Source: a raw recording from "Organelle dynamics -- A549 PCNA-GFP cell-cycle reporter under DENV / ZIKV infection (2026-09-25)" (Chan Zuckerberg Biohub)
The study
Live A549 human lung adenocarcinoma cells, endogenously tagged with PCNA-GFP, were left uninfected or infected with dengue or Zika virus at MOI 5 (70,000 cells seeded per well) and imaged on the mantis correlative label-free and light-sheet microscope. The collection pairs a cell-cycle reporter with label-free imaging during infection; 33 fields were filmed per condition.

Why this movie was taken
It is one dengue field (MOI 5, well C3) of many, not chosen for what it shows, and may be uneventful. Left panel: PCNA-GFP fluorescence (white), a reporter of S-phase DNA replication foci. Right panel: label-free phase of the same field, one plane. 91 frames, 30 min apart, from 3 h to 48 h after infection; virus was added before filming. 0.227 µm per pixel. No channel reports which cells are infected. Fluorescence is a projection that may not span the cells' whole depth, reduced in size, with gamma 0.55 and fixed contrast; the brightest parts can saturate. Bleaching, drift and focus are uncorrected. Fields of one well can overlap, so they are not independent replicates.

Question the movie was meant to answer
How, if at all, do the PCNA signal and the shape, number and behaviour of the cells change over time after exposure to dengue virus?

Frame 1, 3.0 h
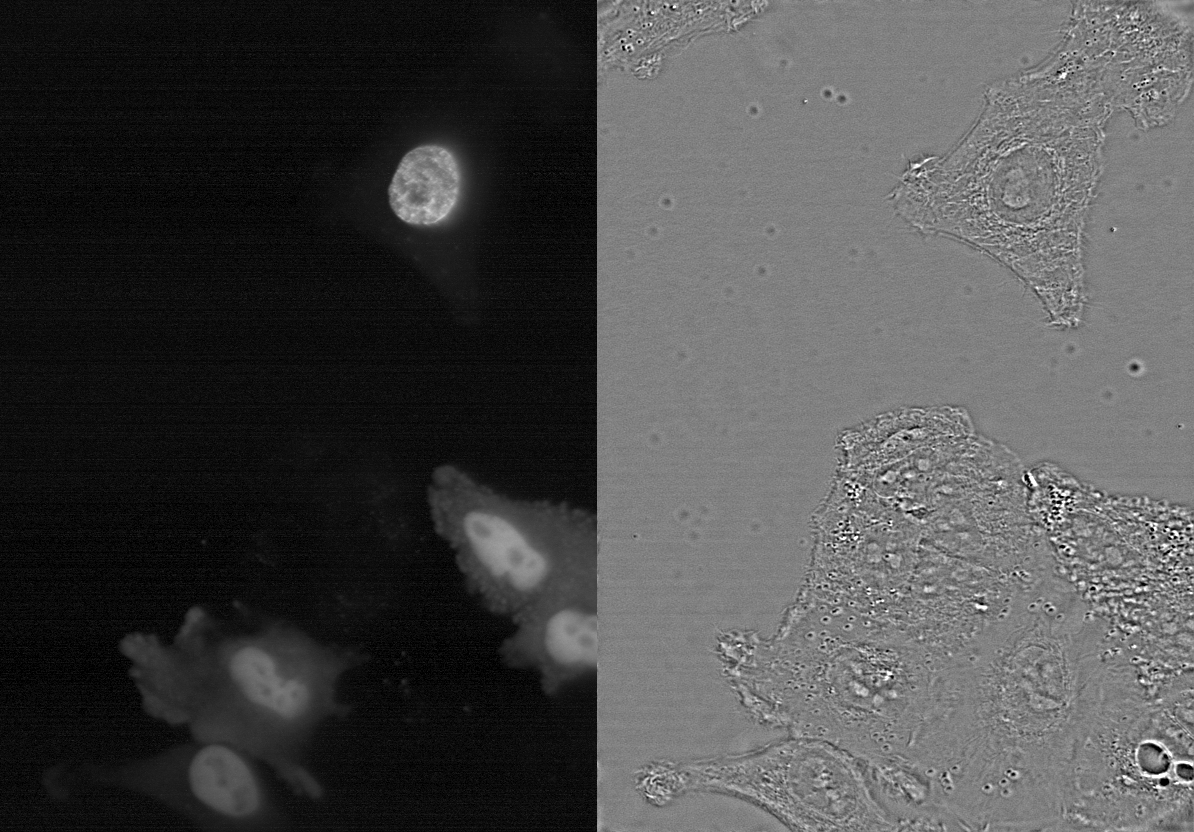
These A549 cells carry GFP on PCNA, the sliding clamp that tethers DNA polymerase to its template, so the reporter shows where each cell is in its cycle. PCNA is diffuse through the nucleus in G1 and G2 and gathers into foci where replication forks cluster in S phase. Dengue virus is known to copy its RNA on remodelled ER membranes in the cytoplasm; the experiment asks whether that burden alters cycling, shape or survival.

At 3 h the cells are out of step with one another. The spread upper cell, which touches a neighbour near the field's edge, is most likely replicating its DNA, because its nucleus is bright and finely granular with PCNA, with little signal in its cytoplasm. The other labelled cells hold smooth nuclear PCNA that leaves nucleoli dark, fitting G1 or G2, and several also show it in the cytoplasm. Several cells in the lower island have clear nuclei and nucleoli in phase but almost no PCNA signal; they may be quiescent, poorly tagged or outside the fluorescence projection.

All the cells are attached, some with ruffled margins, and one cut by the edge of the field holds large vacuoles. Entry and early viral translation may be under way, but nothing here identifies infected cells, so these features serve as a baseline.

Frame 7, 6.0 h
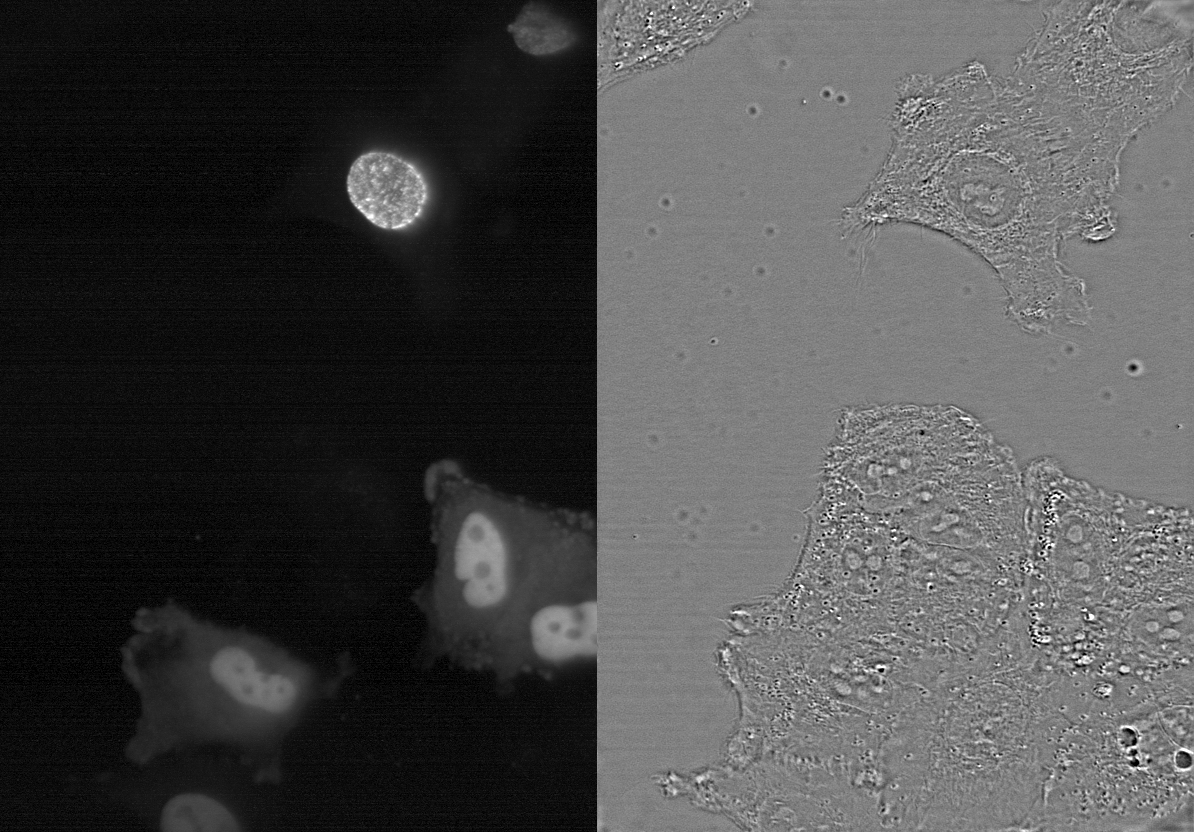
The upper cell is advancing through S phase. At 3 h its PCNA formed a fine, nucleus-wide mesh, but by about 4.5–5 h it had gathered into discrete foci, and by 6 h bright foci line the nuclear edge. This fits a move from early-replicating euchromatin toward mid-S, when forks fire in chromatin at the nuclear periphery. Virus exposure has therefore not stopped replication in this cell, though its infection status is unknown.

The same cell repeatedly throws out and withdraws ruffles at different corners, probing without a sustained front, while its nucleus shifts modestly. The neighbour it touches has moved far enough into view to show a dim, mottled nucleus.

The labelled island cells keep smooth nuclear PCNA and dark nucleoli, so none has visibly entered S phase, although their nuclei turn and change shape. The large vacuoles in the cell at the field's edge have shrunk, perhaps by fusing with other compartments or emptying. No cell divides or dies in view.

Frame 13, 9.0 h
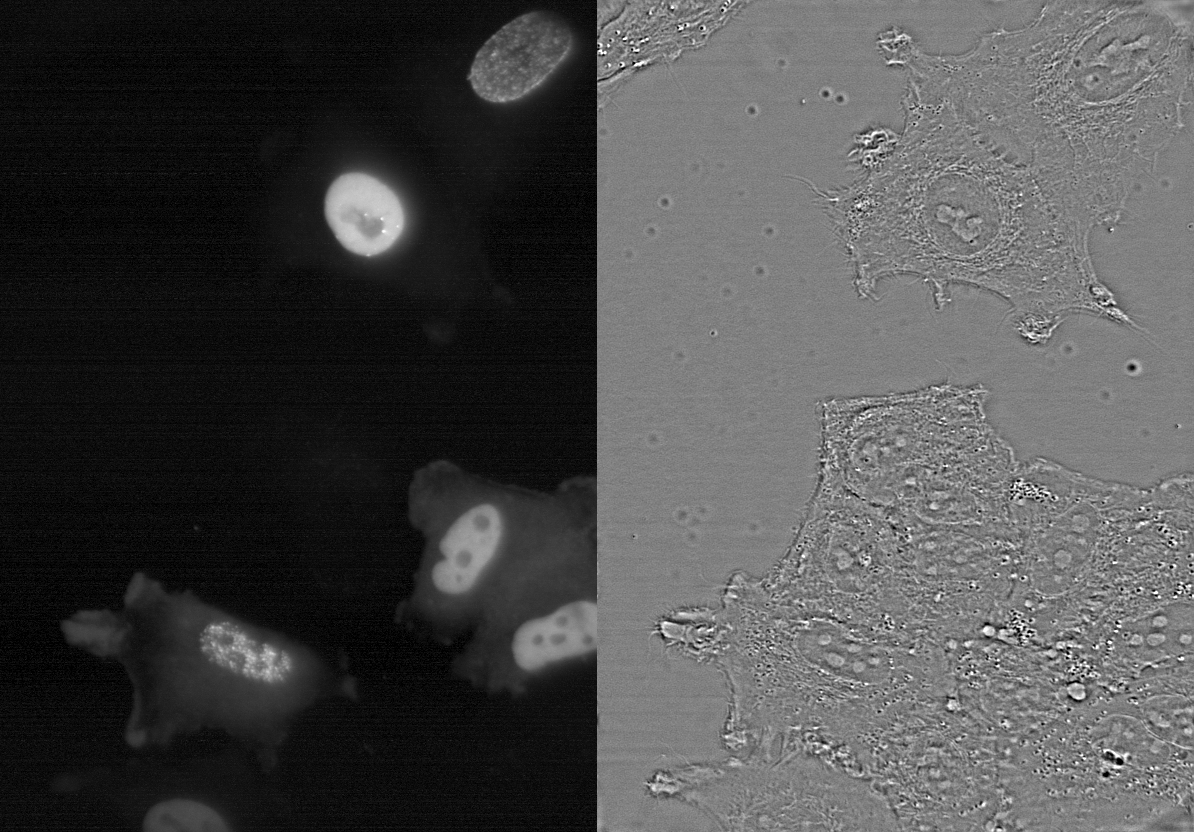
The upper cell has nearly finished copying its DNA. Its PCNA foci grew larger and brighter until about 8 h, became fewer by 8.5 h, and by 9 h most PCNA had returned to a bright diffuse pool. The few dots left beside the nucleoli are probably the last late-replicating heterochromatin, so the cell is reaching the S/G2 boundary after at least 6 h of visible replication.

As it finishes, a lower island cell starts. Its PCNA was smooth at 8.5 h but is gathered into many foci at 9 h, most simply S-phase entry, which places it in G1 before; repair-associated loading is less likely. The upper neighbour's finely speckled nucleus is probably also replicating.

A cell in the lower island rounds up at 6.5 h, appears as two bodies by 7 h and flattens by 7.5 h, fitting division. It shows almost no PCNA signal, so weak signal there need not mean quiescence, as I suggested at 3 h; poor tagging is likelier. Cycling therefore continues in this dengue-exposed field.

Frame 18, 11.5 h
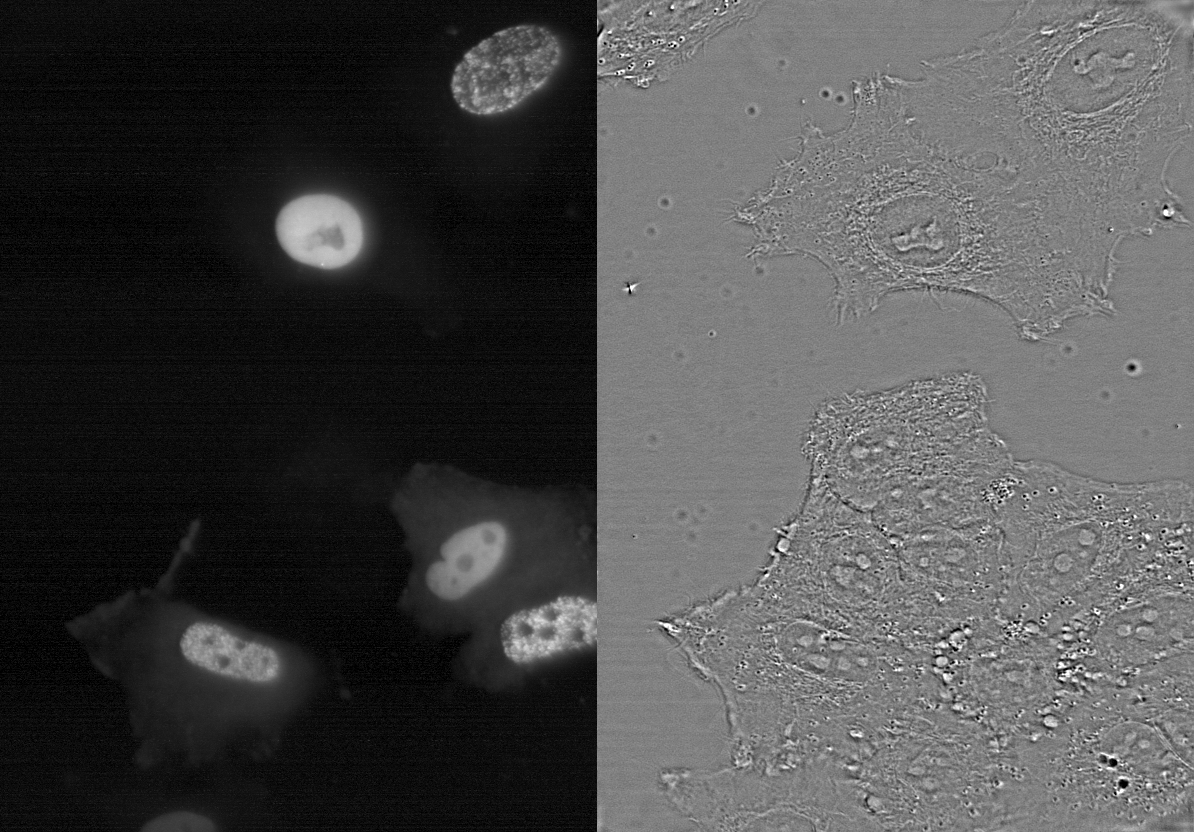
The upper cell has left S phase and now sits in G2. Its last obvious PCNA foci are gone by 9.5 h, and the clamp stays in a smooth nuclear pool around dark nucleoli. One tiny dot at the nuclear edge at 11–11.5 h may be residual late synthesis or repair. The cell is still motile: it pushes out two ruffle-tipped arms by 10 h, then pulls them in and spreads broadly by 11.5 h.

The right-edge island cell starts S phase abruptly, its PCNA smooth at 10 h but clustered into many foci by 10.5 h. The lower island cell, which entered around 9 h, shifts from coarse clumps to a finer, nucleus-wide mesh, probably as more early origins fire. The upper neighbour's speckles coarsen into larger foci, supporting S-phase progression there.

More refractile vesicles surround a cell in the lower island; these could be endolysosomes or lipid droplets, and nothing ties them to dengue. Replication still begins and progresses, with no division or death evident.

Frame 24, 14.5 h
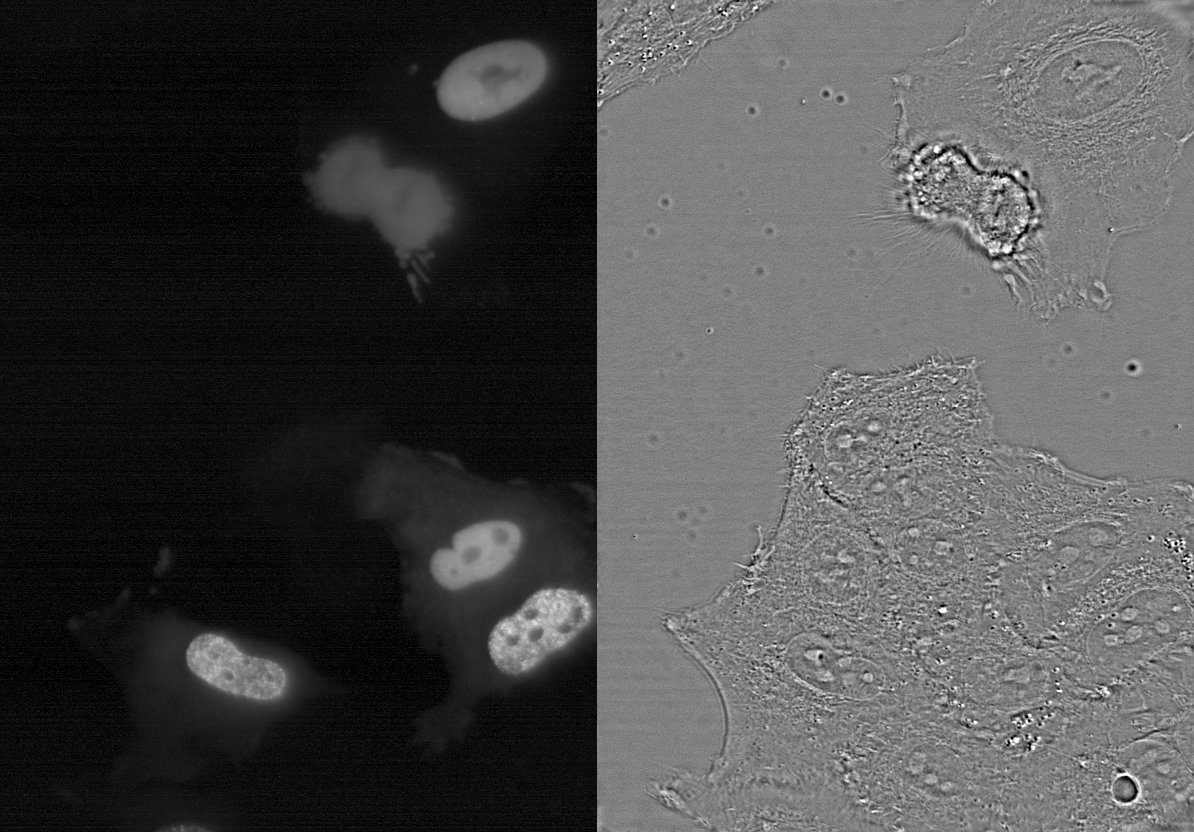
The upper cell completes the cycle followed since 3 h by entering mitosis. Its nucleus is still intact at 13.5 h, but by 14 h PCNA fills the whole cell at lower intensity, most simply because the nuclear envelope has broken down and the pool is diluted rather than destroyed. The cell draws in its broad skirt, leaving retraction fibres, and by 14.5 h a furrow splits it into two similar lobes. Their knobbly margins fit the cortical blebbing of cytokinesis better than death, because the lobes are paired and follow envelope breakdown. G2 thus lasted about 4 h, with no obvious arrest.

The upper neighbour's foci become fewer and very bright by 13 h, then its PCNA is nearly smooth at 13.5 h, marking exit from S phase into G2. The two island replicators still carry PCNA mesh and foci, so their S phase continues.

Many refractile vesicles in the lower island have dispersed or left the focal plane, weakening any reading of them as progressive viral damage.

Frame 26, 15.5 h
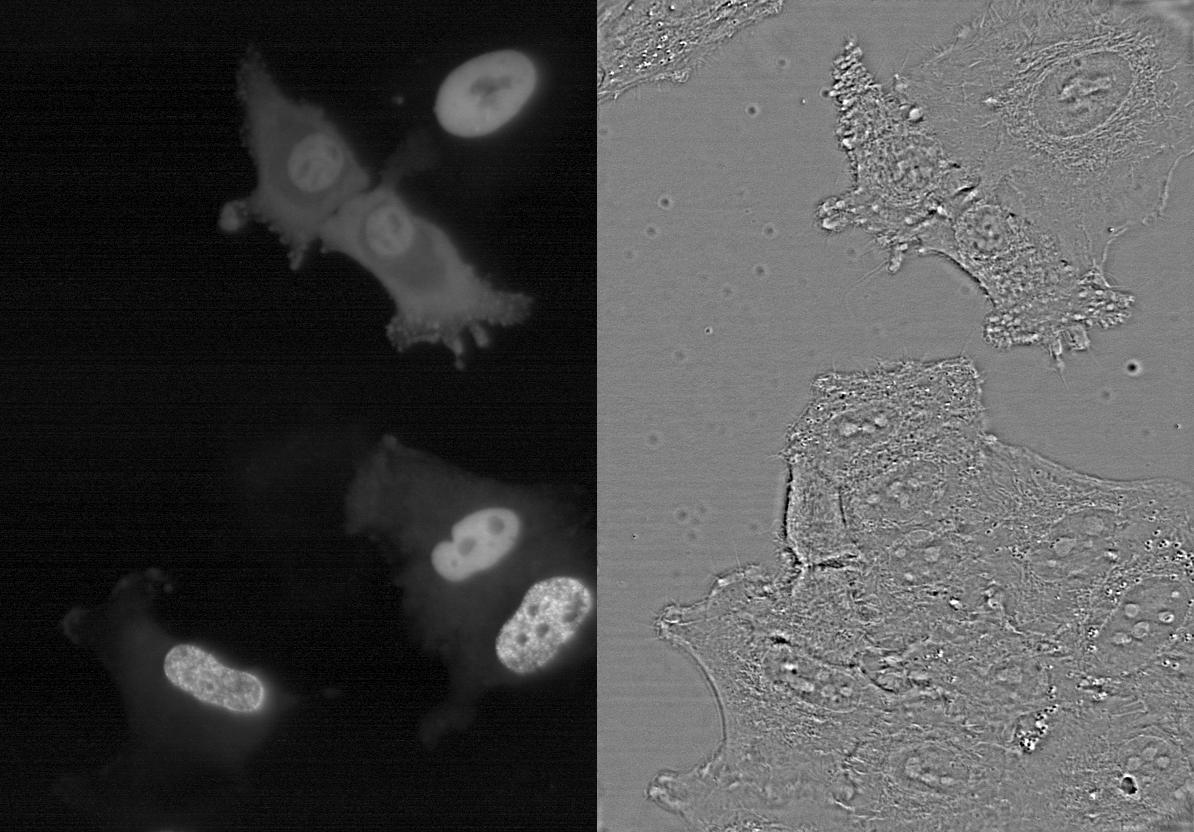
The dividing upper cell has produced two living daughters, which are rebuilding their nuclei and entering G1. By 15 h they have drawn apart, each with a faint nucleus. By 15.5 h PCNA clearly outlines both nuclei against the cytoplasm, so the envelopes have re-formed and nuclear import is reclaiming the clamp. The cytoplasm still holds much of it, fitting incomplete import. Dark patches inside are probably nucleoli reassembling. This confirms the knobbly lobes at 14.5 h as cytokinesis. The daughters stay close at their inner ends while their far ends spread with blebs and ruffles, as cells often do when re-adhering after division.

The upper neighbour keeps smooth nuclear PCNA, consistent with continuing G2. The two island replicators retain mesh and foci, so S phase now spans about 6.5 h and 5 h.

A cell with almost no PCNA signal at the island's edge contracts sharply by 15 h and its visible area narrows further by 15.5 h. Retraction or early mitotic rounding could explain this; I cannot yet tell which.

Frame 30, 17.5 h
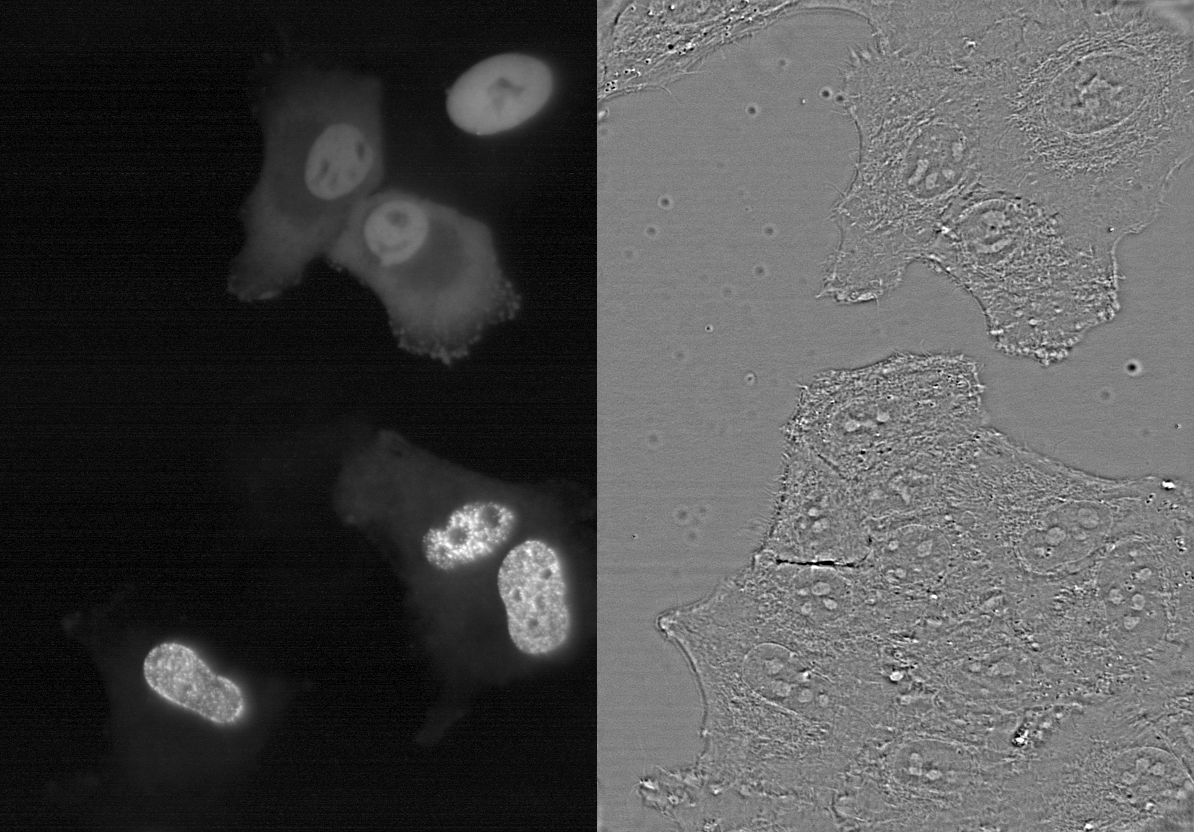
A third labelled island cell starts replicating its DNA. Its PCNA is smooth in the lobed nucleus through 16.5 h, then packed into many bright foci by 17 h, with darker nucleoplasm between them. The clamp has probably been drawn from the free pool as many origins fire within one 30-min interval. S-phase entry means its earlier smooth PCNA marked G1, so nothing in its state blocked G1/S some 17 h after virus addition.

Its two replicating neighbours remain in S phase after about 8.5 and 7 h. The lower one gains a brighter nuclear rim, fitting progress toward mid-S peripheral chromatin. The upper neighbour still looks like G2, now about 4 h long.

The new daughters flatten, lose most of their blebs and enlarge their nuclei around distinct nucleoli, as expected in G1; import remains incomplete.

The edge cell that contracted re-spreads with an intact nucleus by 16.5 h, so it was retracting, not entering mitosis. A sharp boundary remains below it.

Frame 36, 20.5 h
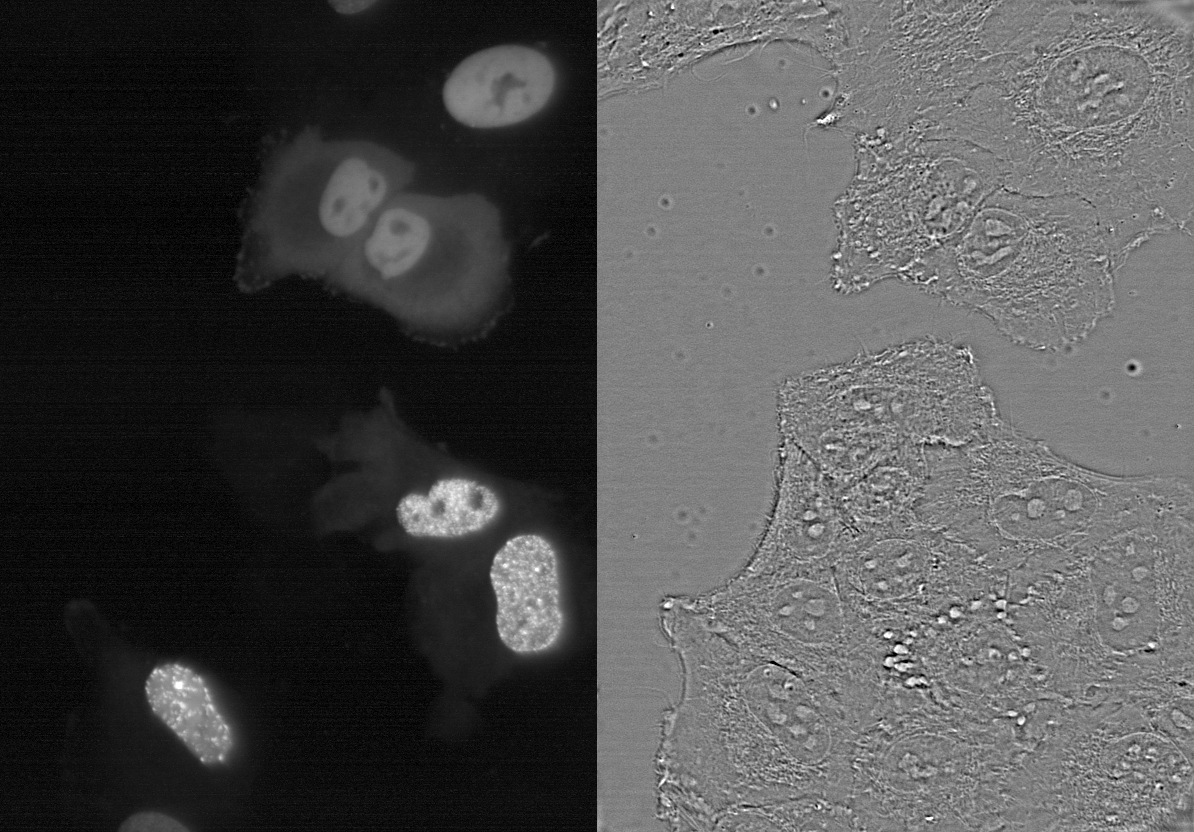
The lower island cell is finishing DNA replication. Its PCNA mesh condenses into fewer, larger foci from 19 h, brightest by 20 h, and by 20.5 h most PCNA is diffuse again, with a few dots left. Probably only late-replicating heterochromatin remains, making its S phase about 11.5 h. The right-edge cell, about 10 h in, gains brighter foci, while the newest replicator shifts from clumps to finer mesh, as its neighbour did.

A nearly unlabelled upper-island cell rounds up by 19.5 h, its faint PCNA spread through the whole cell, and re-flattens by 20.5 h. Two adjacent nuclei now occupy the site of one, so it most likely divided.

The upper neighbour's G2 has reached about 7 h, longer than the upper cell's 4 h; delay or ordinary variation could explain this. The upper daughters still hold cytoplasmic PCNA five hours after nuclear reassembly, so incomplete import alone now seems an unlikely explanation; weak nuclear retention in G1 may contribute. Refractile vesicles gather again around a lower-island nucleus, their cause unknown.

